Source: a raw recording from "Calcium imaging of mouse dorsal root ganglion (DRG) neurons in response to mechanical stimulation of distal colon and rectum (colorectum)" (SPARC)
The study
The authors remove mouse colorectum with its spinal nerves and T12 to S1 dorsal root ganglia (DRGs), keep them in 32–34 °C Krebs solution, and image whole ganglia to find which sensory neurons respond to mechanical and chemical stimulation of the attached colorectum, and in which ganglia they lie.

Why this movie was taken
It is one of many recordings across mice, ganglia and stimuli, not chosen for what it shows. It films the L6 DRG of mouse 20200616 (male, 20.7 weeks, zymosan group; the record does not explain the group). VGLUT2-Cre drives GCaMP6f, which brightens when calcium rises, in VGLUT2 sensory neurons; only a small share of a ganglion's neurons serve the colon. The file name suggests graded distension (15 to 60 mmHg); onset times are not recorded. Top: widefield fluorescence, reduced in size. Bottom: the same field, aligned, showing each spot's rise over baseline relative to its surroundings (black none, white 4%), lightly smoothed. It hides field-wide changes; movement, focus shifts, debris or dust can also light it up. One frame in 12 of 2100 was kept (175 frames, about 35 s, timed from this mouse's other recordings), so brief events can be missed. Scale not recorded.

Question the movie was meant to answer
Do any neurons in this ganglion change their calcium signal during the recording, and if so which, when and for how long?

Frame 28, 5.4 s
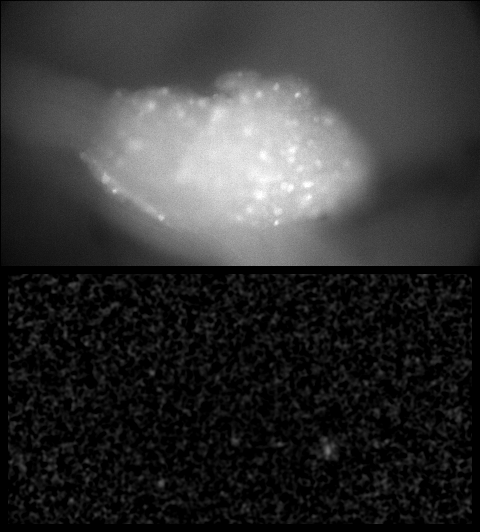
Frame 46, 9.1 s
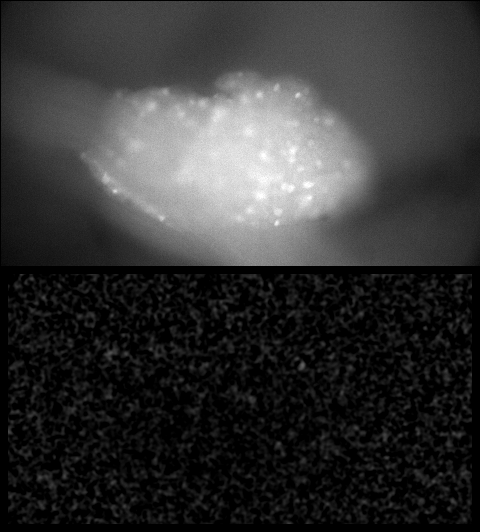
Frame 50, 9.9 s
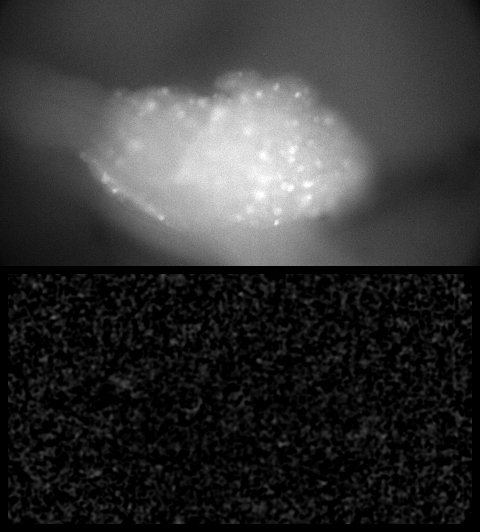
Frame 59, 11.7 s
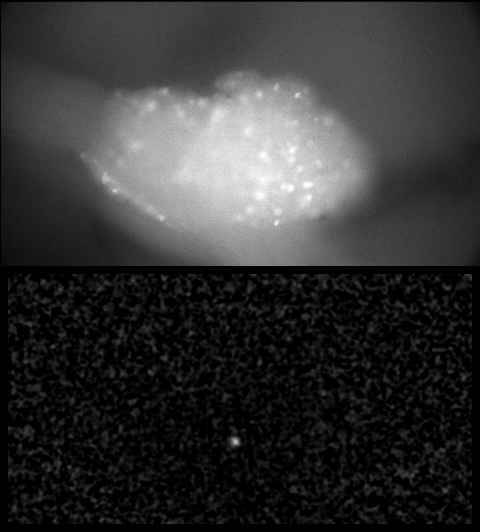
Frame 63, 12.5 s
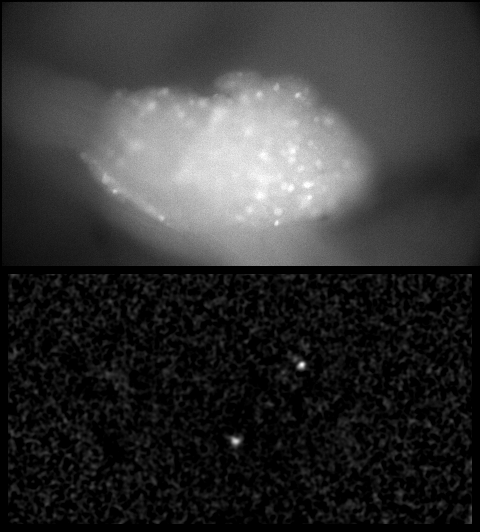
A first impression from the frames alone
One afferent fires in each of four ganglion displacements; its response starts sooner each time but stops growing after the second. Seen (values from the notes): displacements start at about 4.7, 11.4, 17.9 and 24.3 s. This neuron's calcium first rises about 0.9, 0.5, 0.1-0.2 and 0.1 s later, and falls as each displacement ends. Peak signal is about 2% in the first bout and 3.1-3.3% in the second to fourth. Established: slowly adapting stretch afferents fire through a stimulus and can reach a plateau, and stronger stretch can shorten first-spike latency. Inference: if the displacements are increasing pressure steps, this cell has a low threshold and an early plateau, and its onset time may keep carrying intensity information after amplitude saturates. Step order, repeated-stimulus sensitisation, GCaMP6f nonlinearity and added edge brightness in the fourth bout are alternatives.

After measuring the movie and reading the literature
Gut-stretch neuron starts sooner as tissue moves faster
One sensory neuron in a mouse ganglion brightens in all four bowel stretches, weakly in the first and about equally in the rest, and it starts sooner after each stretch begins, much of which goes with the tissue itself moving faster at each step.

Recorded pressure, randomised steps and full-rate frames are not available, so the cause of the timing trend is untested. This is one cell in one mouse.

The cell is real. A small round source on the upper edge of the L6 ganglion brightens in four of four bouts. Its weakest bout scores 2.55, against a best of 1.12 among 30,983 other positions, and it survives a fit removing neighbour brightness, shift and defocus. Bout means are 3.6, 8.6, 8.1 and 8.2 grey levels, error near 0.26. Growth stops after the second bout, and display clipping is not the reason.

The deposited film was already motion-corrected, and its black borders hold the real movement. Restored, it shows four plateaus about 6.5 s apart, as expected of the published 15-30-45-60 mmHg, 5-s staircase; another mouse shows the same timing with rising displacement. Pressure order is inferred.

From the start of movement the cell's delay falls: 0.91, 0.70, 0.41, 0.21 s. Frame sampling alone would rarely do this (0.6% of simulations). The same cell repeats the order in a second recording. But the movement also gets quicker: 0.76, 0.49, 0.43, 0.19 s, and 0.59, 0.58, 0.33, 0.29 s in the second recording. Measured from the end of movement, delays are 0.15, 0.21, -0.02, 0.01 s and 0.23, -0.06, -0.03, -0.06 s. That removes 80% of the fall in one recording and half in the other.

Several measurements go against a purely mechanical account. From 50% of travel the delays still fall (0.62 to 0.11 s), as they do slightly from 85%; in the second recording the 20-85% travel time is not monotonic; in another mouse only the first movement is slow; and no fixed position triggers the cell, which is quiet after step 4 at the position where it started in step 1. Step order and leftover stretch remain open.

The plateau is also less clean on repeat: bout means 1.9, 2.5, 2.5, 3.0 in a blurred plane. During shear the cell responds for about 22 s without displacement steps, near the same panel level. That suits a cell or indicator ceiling and the laboratory's muscular-mucosal class, a known pelvic type.

The source passages read classify cells by the steps they answer, not by onset time. Early plateaus and sensitivity to filling rate are described in bladder. I judge this a real example of a known kind, its latency trend at least partly mechanical.

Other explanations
1. Intrinsic latency code that outlasts amplitude saturation (about 12%). For: delays still fall from the 50% and 85% markers. Against: little remains after ramp end in either recording; pressure, order and movement speed are confounded.
2. Step order: sensitisation or pre-stretch left from earlier steps (about 20% as main cause; not excluded). For: gap position does not return to zero, 0.40, 0.81, 1.23 px. Against: nothing testable in one order; published colonic nerve responses to repeats shrink (different nerve and interval).
3. Indicator ceiling makes the plateau (about 35% as a contributor). For: single-spike resolution is mostly lost at 4 Hz; shear reaches a similar panel level, which is itself near the 4% clip. Against: 8 Hz was reported to raise the signal above 4 Hz.
4. Movement or focus artefact (under 3% for the cell). For: other spots show small step-shaped rises and the bright neighbour also rises. Against: the weakest cell score is over twice the best of 30,983 positions; irregular bursts within steps; shear response without displacement steps.
5. A weak first response is detected late (minor contributor). For: step-1 interval is wide, 4.8-5.6 s. Cannot explain steps 2-4, which have similar size.

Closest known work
NEAREST: PMC7991386 (opened in parts): same laboratory, preparation and cell classes, including afferents that answer all four steps. Left as new: only the onset timing of one cell relative to tissue movement.
PMC6513768 (opened in parts): same preparation, L5-S1, 791 cells; Figure 3B caption is responses to graded distension. No latency analysis in the passages read.
PMC6288476 (review, passages read): low-threshold pelvic muscular/mucosal afferents, about 25% of mechanosensitive pelvic afferents.
PMC13254814 (bladder preprint, passages read): low-threshold type II afferents plateau below 20 cmH2O in physiological filling but rise linearly to 60 cmH2O in noxious filling; fast filling increases discharge. Differs in organ and method.
PMC4220011 (passages read): splanchnic colonic nerve, repeat phasic distensions at 9-min intervals give smaller peaks until stable.
PMC3380032 (abstract only): muscle spindle peak firing rises with ramp speed.

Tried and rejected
First registration script failed on a library argument, rewritten. Residual shift as stimulus marker rejected because the stack is already motion-corrected. A fixed tissue position as trigger was tested and failed. In the 20200910 movie displacement failed (missing values) and steps come 3-4 s earlier, so its shared-window delays were not used. Mean fluorescence is ambiguous for bout 1. Step-locked spots in the other mice grow with displacement and often lie on edges, so they were not taken as cells. Searches for latency or distension-rate coding found no direct colorectal match. My first draft put 80% of the trend down to mechanics in general; that holds only for the main movie with the ramp-end marker.
PROCESSING CHECK: the lower panel is smoothed in time and clipped at 4%, so onsets and amplitudes were measured on raw upper-panel frames. Keeping 1 frame in 12 limits timing to 0.2 s; it cannot make the whole 0.57 s fall, but could make the small remainder. The border-based displacement moves in near-pixel jumps, so ramp times carry more error than the fit intervals show.

